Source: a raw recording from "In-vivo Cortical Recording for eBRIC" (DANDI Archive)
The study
Asks whether eBRIC can report sensory activity in the living mouse brain. Mice received AAV-hSyn-eBRIC in the whisker barrel cortex and a chronic cranial window, and were imaged under light isoflurane.

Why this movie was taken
It is one of several label-free wide-field recordings testing whether the injected region responds to electrical whisker-pad stimulation. It shows blood, not calcium, in female mouse 582364L. Top left: reflected light, vessels dark. Top right: reflectance change, darker = more absorption by haemoglobin, ±7.1%. Bottom left: laser speckle flow index, brighter = faster, log scale. Bottom right: flow change, brighter = more flow, ±18.8%. Changes are against each pixel's median over the clip, not a pre-stimulus baseline; mid-grey is no change. The clip has 107 frames, 1 s apart (0-106 s), each averaging four raw frames per channel; flow also has a 3-frame running mean and its change is smoothed, blurring brief or fine events. Motion was not corrected, so shifts can leave edges along vessels. Stimulus times, wavelengths and spatial scale are not recorded; the picture may be rotated or mirrored.

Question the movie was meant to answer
Do blood flow or reflectance over the barrel cortex change during the recording, and if so, when and where?

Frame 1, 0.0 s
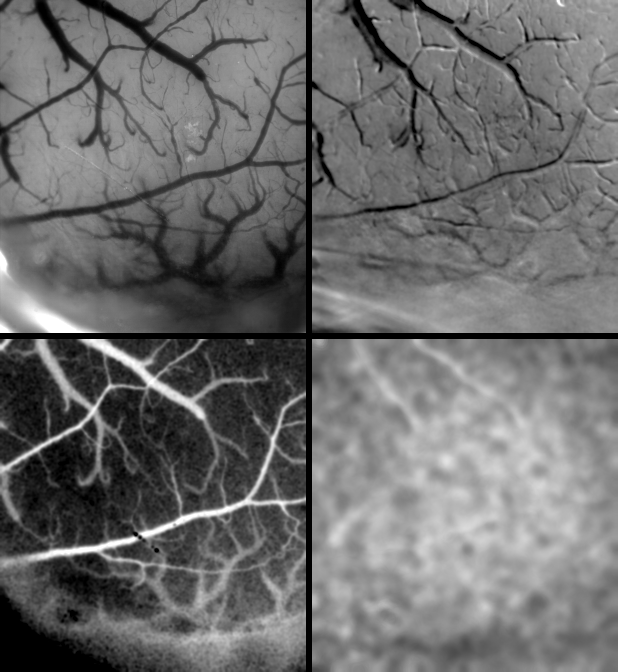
This is the living cortical surface of a lightly anaesthetised mouse, seen through its blood supply. The long mid-field vessel and the slender branch that crosses the upper trunks, apparently passing over the left-hand one, are probably pial arteries, because they are paler for their calibre and carry the fastest flow. The thick, darker, slower trunks above and the stubby trees below are probably veins. Arteries feed penetrating arterioles and capillaries too small to resolve here, and veins collect the outflow.

In barrel cortex, active neurons and astrocytes are known to relax arteriolar smooth muscle, so local flow rises within seconds and haemoglobin content and oxygenation change. Whisker-pad stimulation should engage this neurovascular coupling, though no calcium or neuronal signal is recorded here.

The cortex begins with flow modestly above its clip median across a broad, patchy central territory. This could be a response already under way, a spontaneous vasomotor swing or slow drift; one frame cannot decide. Paired dark and light edges show that the tissue sits slightly off its usual position, and the bright flow lines beside the upper veins lie off the vessel centres, so they are mostly displacement. The left-hand vein and the vein at the left margin, however, are darker across their whole width, so their blood probably absorbs more now than later in the clip: more of it, or less oxygenated.

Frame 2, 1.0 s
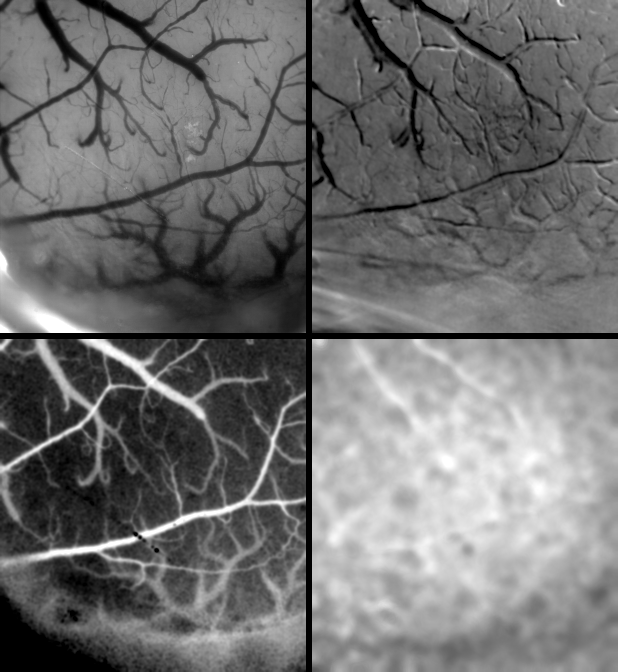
Blood flow is rising across the cortex. Almost the whole exposed surface gains about 3-6% within a second and the central territory between the upper veins and the main artery reaches the highest level, while the tissue along the lower margin changes less.

Absorption deepens with flow, by a similar 1.2-1.4% in left, central and right upper tissue. It is darkest among the fine vessels beneath the right-hand upper vein, but that area already absorbed more at 0 s. More haemoglobin throughout would fit arterioles relaxing and small vessels filling over a wide area, but without the wavelength I cannot separate blood volume from oxygenation.

This growing, coupled change makes slow drift alone less likely. Neurovascular coupling would produce it, but its breadth gives no local whisker focus, so a spontaneous vasomotor or arousal-related surge is at least as possible, and body movement can also inflate speckle flow. The three-frame averaging blurs the true onset, and the main artery shows no clear widening.

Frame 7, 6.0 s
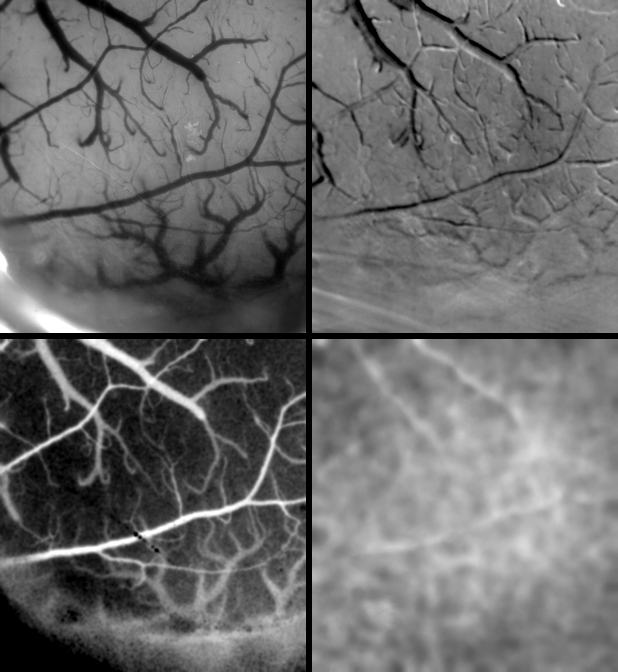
The cortex completes a brief hyperaemic surge: flow climbs to a peak at about 2-3 s, then falls back over the next three seconds. The strongest tissue gains, averaging about 16%, lie in the central and mid-left territory around the ends of the upper veins, where the display saturates locally (above 18.8%), so the true local peak is hidden.

Absorption deepens broadly with flow to 2-3% by 3 s, and by 6 s has cleared in the upper-left tissue while a trace remains centrally. Arterioles probably relaxed and then regained tone, but their calibre change is not resolved. The bright flow lines along the upper veins lie off the vessel centres and share a steady displacement of the cortex with the dark vessel edges, so they do not show venous drainage.

By 6 s, upper-left tissue has returned to about its median or slightly below, while central and right tissue keeps a small excess. This rise and fall argues against slow drift; whisker stimulation is plausible, but its breadth leaves arousal or movement possible.

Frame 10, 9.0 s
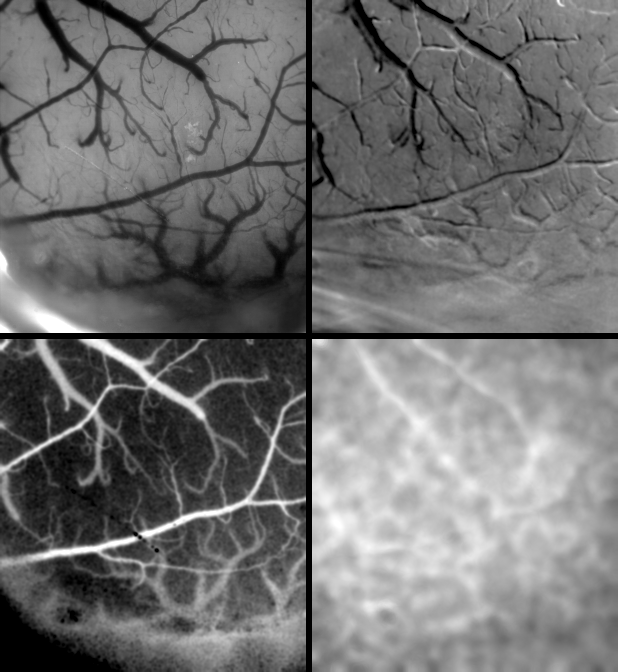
The cortex enters a second flow rise. Flow stays near its low at 6-7 s, then climbs through 8 and 9 s without reaching the first surge's peak. Mid-left tissue gains most, to about 11% above its median, and upper-left tissue swings from about -2% to +7%, while the upper right rises least. The rise is therefore broad but weighted to the left and centre.

Absorption deepens again across the upper cortex by 9 s, so haemoglobin content or oxygenation is changing alongside flow, as in the first surge. Arterioles are probably relaxing again. The bright lines beside the upper veins and main artery belong to the same steady tissue offset as before, so I would not read them as extra flow in those vessels; the main artery shows no clear dilation.

A repeat this soon could be another stimulus, or a spontaneous swing: in mouse somatosensory cortex, baseline fluctuations near 0.1 Hz can exceed the response to a whisker (PMC8270975). The cortex's displacement barely changes as flow rises, so movement explains little of it.

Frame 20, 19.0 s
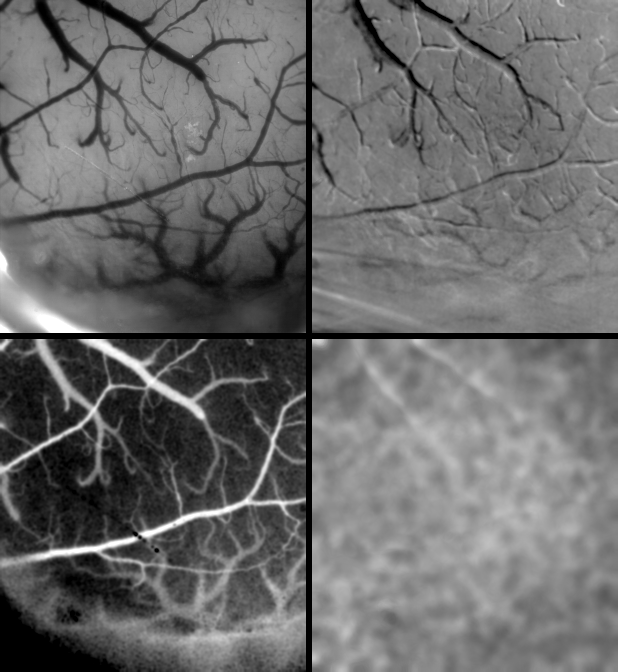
The cortex finishes its second flow surge and runs through a third. The second peaks at about 10-11 s and eases to a shallow trough at 13-14 s, when flow is still about 3-7% above its median. Flow then climbs again to 16-17 s and is back near its median by 19 s.

The third surge favours the left: upper-left and mid-left tissue reach about 12% above median, the upper right only about 3%. Absorption across the upper cortex eases at 12-14 s, deepens at 16-17 s, most on the left, and clears again, so haemoglobin still follows flow. Left-side arterioles have probably relaxed more than those on the right.

Peaks roughly 7 s apart suggest rhythmic arteriolar tone, probably vasomotion, though regularly repeated stimuli could pace it too. The shifting focus is less expected if one barrel territory were driven each time. Displacement streaks at the lower margin are strong at both 14 s and 16 s, in trough and surge alike, and the cortex itself holds a nearly constant offset throughout, so displacement does not explain the surges.

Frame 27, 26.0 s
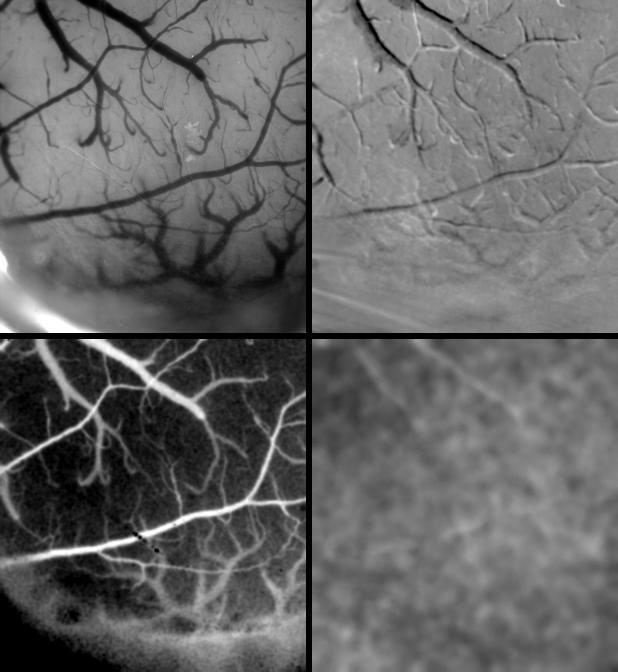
The cortex's flow stops surging and settles, then dips. From 19 to 24 s tissue flow hovers within a few per cent of its median, with a weak excess in the centre and right. By 25-26 s flow falls below the median, most clearly around the left-hand upper vein (about -7%), the side favoured by the third surge, while the right ends close to its median. Tissue there also becomes slightly paler, so haemoglobin absorption still falls with flow. Arterioles feeding that side have probably regained tone.

A fourth surge was due near 23-24 s on the earlier 7 s spacing. Flow does rise at 23 s and absorption deepens by about 1%, but only weakly and more on the right. That weakens the case for a steady rhythm, whether vasomotion or regular stimuli, although vasomotion can wax and wane. The cortex holds almost the same small offset as during the surges, so reduced movement does not account for the calm, and the lines beside the upper veins and main artery still mark that offset rather than flow in the vessels.

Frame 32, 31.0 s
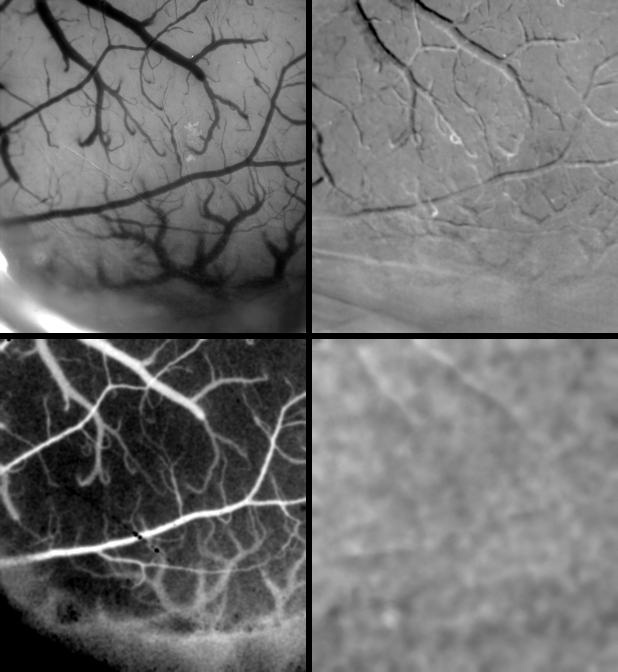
The cortex recovers from its dip, with flow returning gradually to just above its median rather than surging. Tissue around the left-hand upper vein stays lowest through 27 s, begins to refill at 28 s and by 31 s has overtaken the rest, about 5% above its median. The central and right tissue returns to its median earlier, around 28-29 s, so the left recovers last but rises furthest. Absorption across the upper cortex deepens between 28 and 30 s as the earlier pallor fades, so haemoglobin still follows flow.

Arterioles on the left probably relaxed again after a spell of higher tone, as in a weak vasomotor swing. The slow, shallow climb looks less like a fresh stimulus response than the opening surge did, but a weak one is not excluded.

The veins and the left part of the main artery show paired bright and dark edges, pointing to displacement, so their signals are poor evidence of changed vessel flow. The left-hand vein is still darker than the nearby tissue across its width, but less so than at the start, so its blood is slowly absorbing less.

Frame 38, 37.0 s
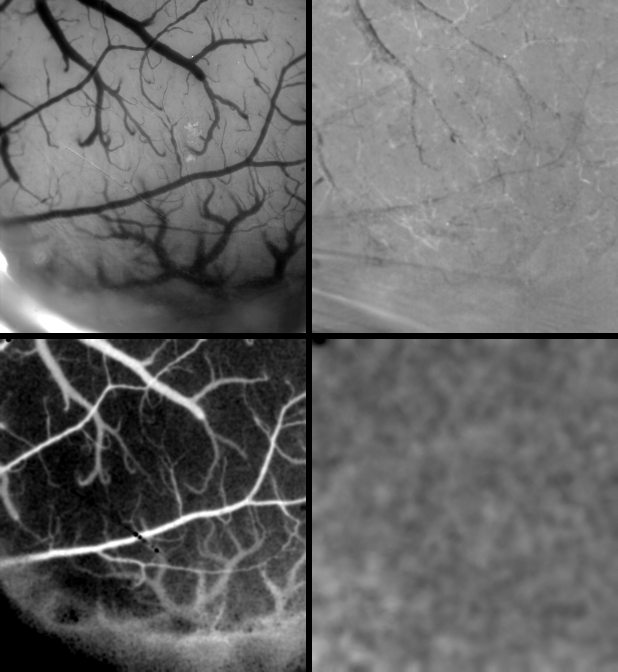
The cortex lets its shallow recovery lapse and slides into another low-flow phase. Left-side flow eases from about 4% above its median at 32 s to near median by 34-36 s, with central and right tissue 1-2% below. At 37 s flow drops across the whole upper cortex, to about -4% to -5% at the upper left and -3% to -4% elsewhere, while the lower-left margin stays near its median. Arterioles supplying the upper cortex have probably regained tone, and tissue pales by about 1% at the upper left, consistent with less haemoglobin in small vessels.

The left-hand vein instead looks darker than the surrounding tissue at 36-37 s. The cortex has by now settled within a few hundredths of a pixel of its usual position, so displacement is an unlikely cause; slower drainage of less oxygenated blood could do this, or a wavelength effect.

The bright lines beside the upper veins disappear by about 33-34 s just as the tissue offset ends, as expected if they were displacement. No new surge appears; the repeated dip favours slow vasomotor swings, though spontaneous state changes remain possible.

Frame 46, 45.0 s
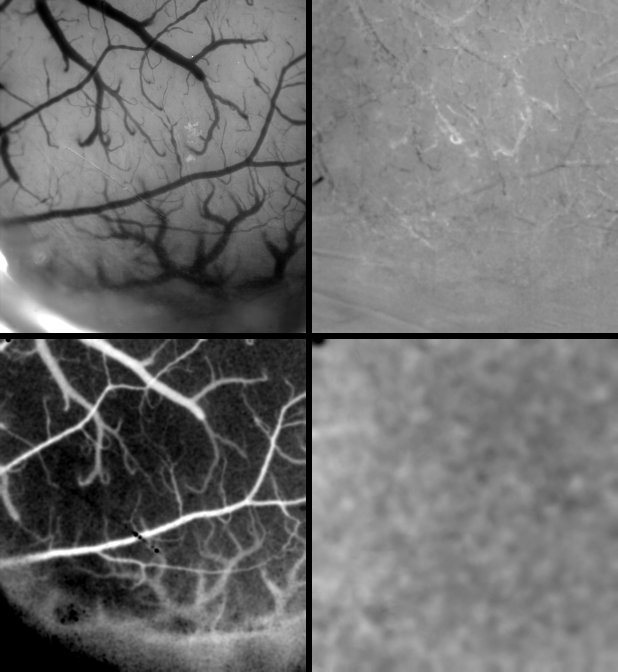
The left cortex ends its low-flow phase with a quick rebound. Flow is lowest around the left-hand upper vein at 38 s (about -7%) and stays low there through 42 s, while the right returns to its median by 41-42 s. Between 42 and 44 s the left side climbs past its median, and by 45 s it leads, with the right only near baseline.

Absorption in the upper-left tissue deepens by about 2.5% between 43 and 45 s, so arterioles there have probably relaxed and more haemoglobin has entered small vessels. Rises near 3, 10, 17, 31 and 45 s fall close to multiples of about 7 s with beats missing. So few events are weak evidence of rhythm, and a rhythm would suit either waxing and waning vasomotion or paced stimuli.

The left-hand vein's darkening at 37 s largely fades by 44 s, as faster washout of deoxygenated blood would predict. However, branches of both upper veins turn paler than the tissue, and the right one's also did so at 39 s when flow was low, so paleness does not simply track washout; better-oxygenated or less blood, or narrowing, remains possible.

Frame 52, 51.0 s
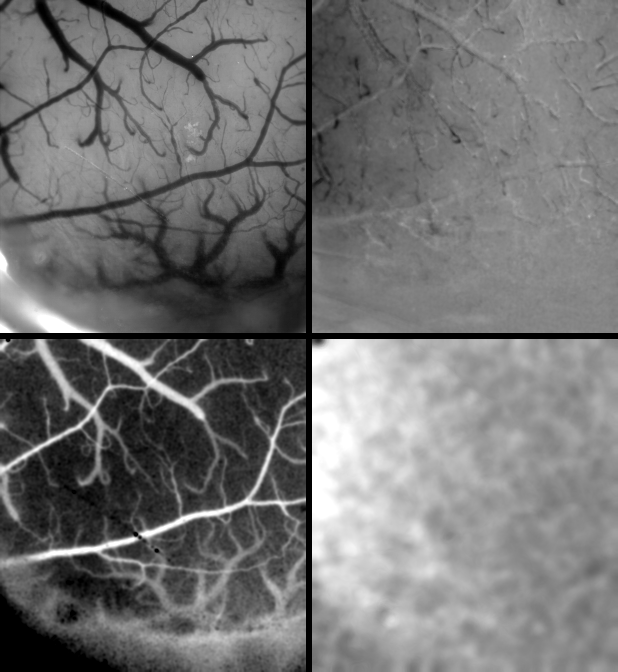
The left cortex launches its most focal surge so far, after a brief low. Its 45 s rebound fades by 46-47 s and flow stays below its median through 49 s. Flow is already rising on the left at 50 s and jumps at 51 s to about 14% above median in the upper-left tissue, saturating the display along the left margin and grading away toward a near-median right side; the focus may extend beyond the window.

Absorption deepens in the same upper-left tissue and its fine vessels, by about 4% over two seconds. Because this signal lacks the running mean, it supports a genuine, fast haemoglobin change, probably as arterioles relax and small vessels fill.

The slender probable artery stands out as paler than the darkened tissue around it, as expected if small vessels fill while the artery itself changes little; better-oxygenated arterial blood is another possibility.

The surge follows the last by 6-7 s, again close to the opening spacing. Its steep, one-sided onset makes a stimulus response more plausible, but spontaneous vasomotion is not excluded. The cortex shifts by no more than a few hundredths of a pixel, so displacement does not explain it.

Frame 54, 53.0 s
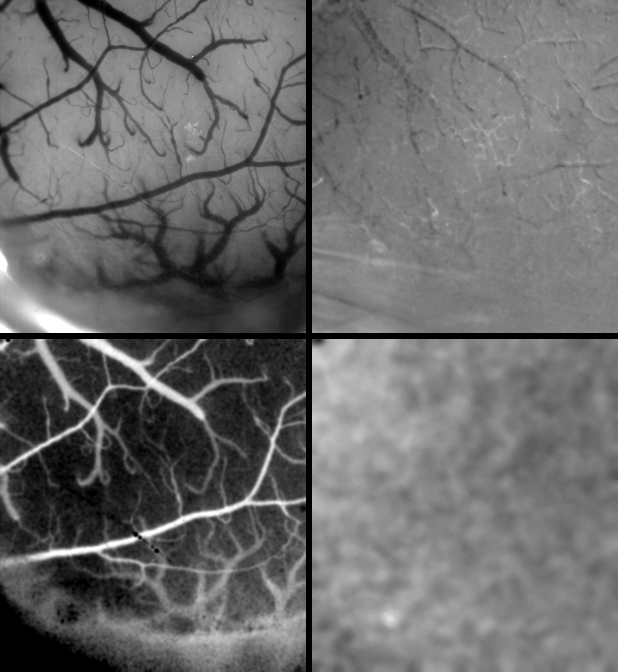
The left cortex holds its surge for about a second more, then begins to let it go quickly. At 52 s flow still saturates along the left margin and in the upper-left corner, averaging about 15% above median in the upper-left tissue; by 53 s about 6% remains there, while parts of the right fall slightly below their median. Absorption in the upper-left tissue follows: it is deepest at 52 s and has lost a little under half of its depth by 53 s, so fine vessels there are still partly filled as arterioles probably regain tone.

The left-hand upper vein and its branches turn darker than the tissue at 52 s and stay partly dark at 53 s, which could be delayed drainage of the surge's blood. The right-hand vein and the main artery change little by comparison. The pale central network overlaps reflective flecks, so I would not read it as capillaries.

The absorption change over the same tissue supports a real blood response, and the cortex shows almost no displacement between 50 and 53 s. A brief stimulus and a spontaneous burst of vasodilation both remain possible.

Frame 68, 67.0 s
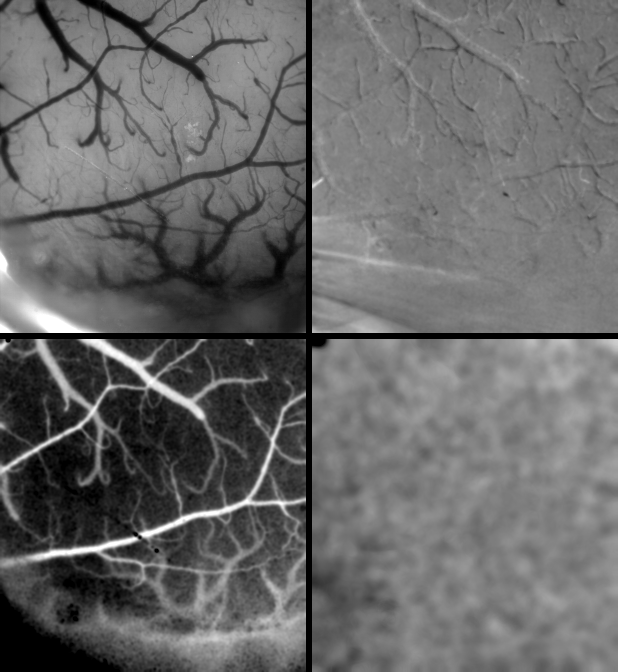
The cortex ends its surge, rebounds once into a longer plateau, then quietens. By 54-55 s tissue flow is back within about 3% of its median and absorption is paler. The upper veins and their branches also turn distinctly pale at 55 s, while the main artery changes much less. This vein selectivity, with the cortex almost still, favours better-oxygenated or less blood; oxygen-rich blood may be reaching the veins a few seconds after the surge.

Flow is up again by 57 s, broadly at first, and the upper-left tissue holds about 6% above its median until 61 s while lower and right tissue fades sooner. Absorption on the left deepens twice under this plateau, at 57 s and more strongly at 61 s, so arterioles there have probably relaxed in two pulses. The excess fades at 62-63 s; flow is slightly low at 64-65 s and near median by 67 s.

Rises near 45, 52 and 57-61 s echo the opening spacing of about 7 s only loosely, then lapse. Waxing and waning vasomotion or a short stimulus train could do this. The low-flow patch at the lower-left margin lies beside displacement streaks, so I would not call it lost perfusion.

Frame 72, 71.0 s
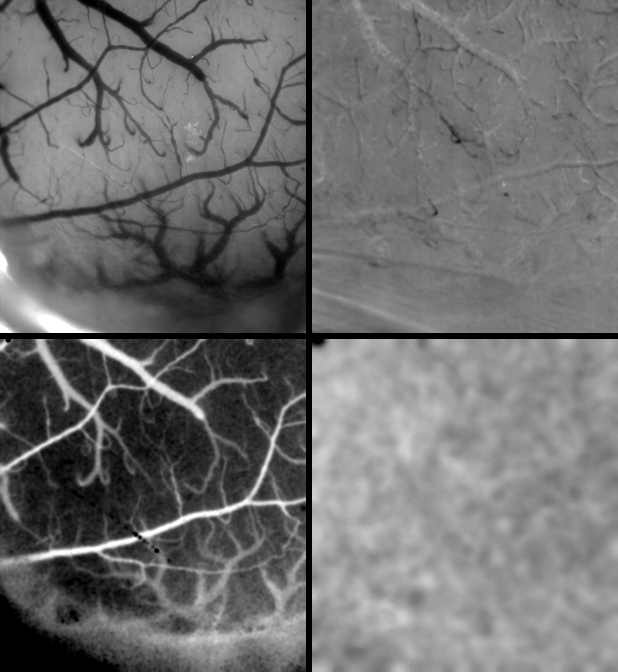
The left cortex begins another flow rise after a shallow low. Tissue flow slips below its median at 68-69 s, recovers on the left at 70 s while the right stays low, then rises broadly at 71 s. The gain is strongest around the left-hand upper vein, about 7% above median. Upper tissue is palest at 69 s and darkens by 71 s, so haemoglobin again follows flow, probably as left-side arterioles relax and small vessels fill.

No clear rise marked 65 s on the earlier 7 s spacing, so any rhythm skips beats. That fits waxing and waning vasomotion, although irregular spontaneous activity or stimuli could also do it.

The upper veins are pale at 69-70 s without a surge just before, which weakens my explanation of delayed oxygen-rich blood. The lower-margin streaks reverse at 69 s as the lower-left low-flow patch vanishes, so displacement at that margin probably explains the patch. The cortex around the veins barely moves.

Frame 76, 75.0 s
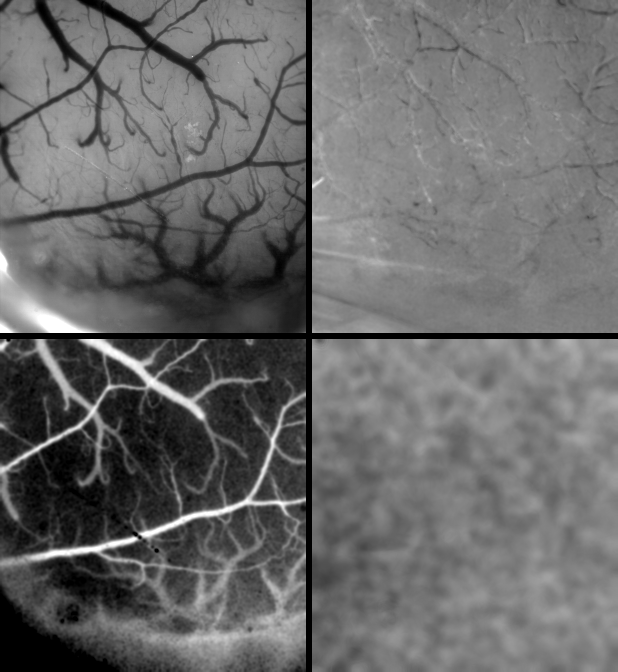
The left cortex completes its surge and loses it within about three seconds. Flow peaks at 72 s, about 11% above median in the upper-left tissue around the left-hand upper vein and 5-8% elsewhere in the upper cortex. It falls first at the lower-left margin by 73 s while the upper tissue stays raised. By 75 s upper tissue is only back to about its median, and flow is below it mainly on the mid-left and lower-left side.

Upper-left tissue absorbs most at 72-73 s, is still more than half as deep at 74 s and returns to its median at 75 s. Haemoglobin again follows flow, perhaps clearing slightly later, probably as arterioles relax and then regain tone. The surge is broader than the 51 s one and spares little of the upper cortex, which gives no local focus; a spontaneous vasomotor swing or a stimulus remains possible.

The slender probable artery is dark near its crossing with the right-hand vein, but it has been so since about 60 s and barely changes through this surge, so it is not evidence of dilation here.

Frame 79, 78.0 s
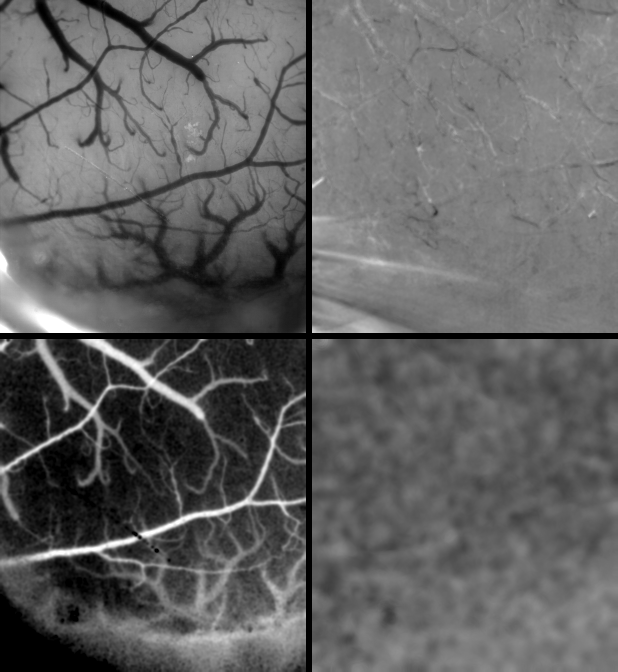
The cortex now drops into a post-surge low on both sides. Flow sags evenly through 76-77 s, then falls to about 5% below median across the whole upper cortex by 78 s, while the lower margin changes less. Only the mid-left and lower left were low at 75 s; the rest has caught up, with no clear leading side. Arterioles across the upper cortex have probably regained tone.

Tissue absorption barely changes as flow falls. A fall in volume offset by more deoxygenated blood could hide the change, or a state-related drop in flow could lower velocity before volume. Timing may be enough, though: each flow value averages its neighbouring seconds, so the flow fall shown at 78 s may partly belong to the next second.

The left-hand vein's trunk is pale at 76 s, about 4 s after the surge, and is back to the tissue level by 78 s. This matches the 55 s timing and modestly revives delayed oxygen-rich drainage. Lower-margin streaks strengthen too, but the cortex stays in place. No new response appears.

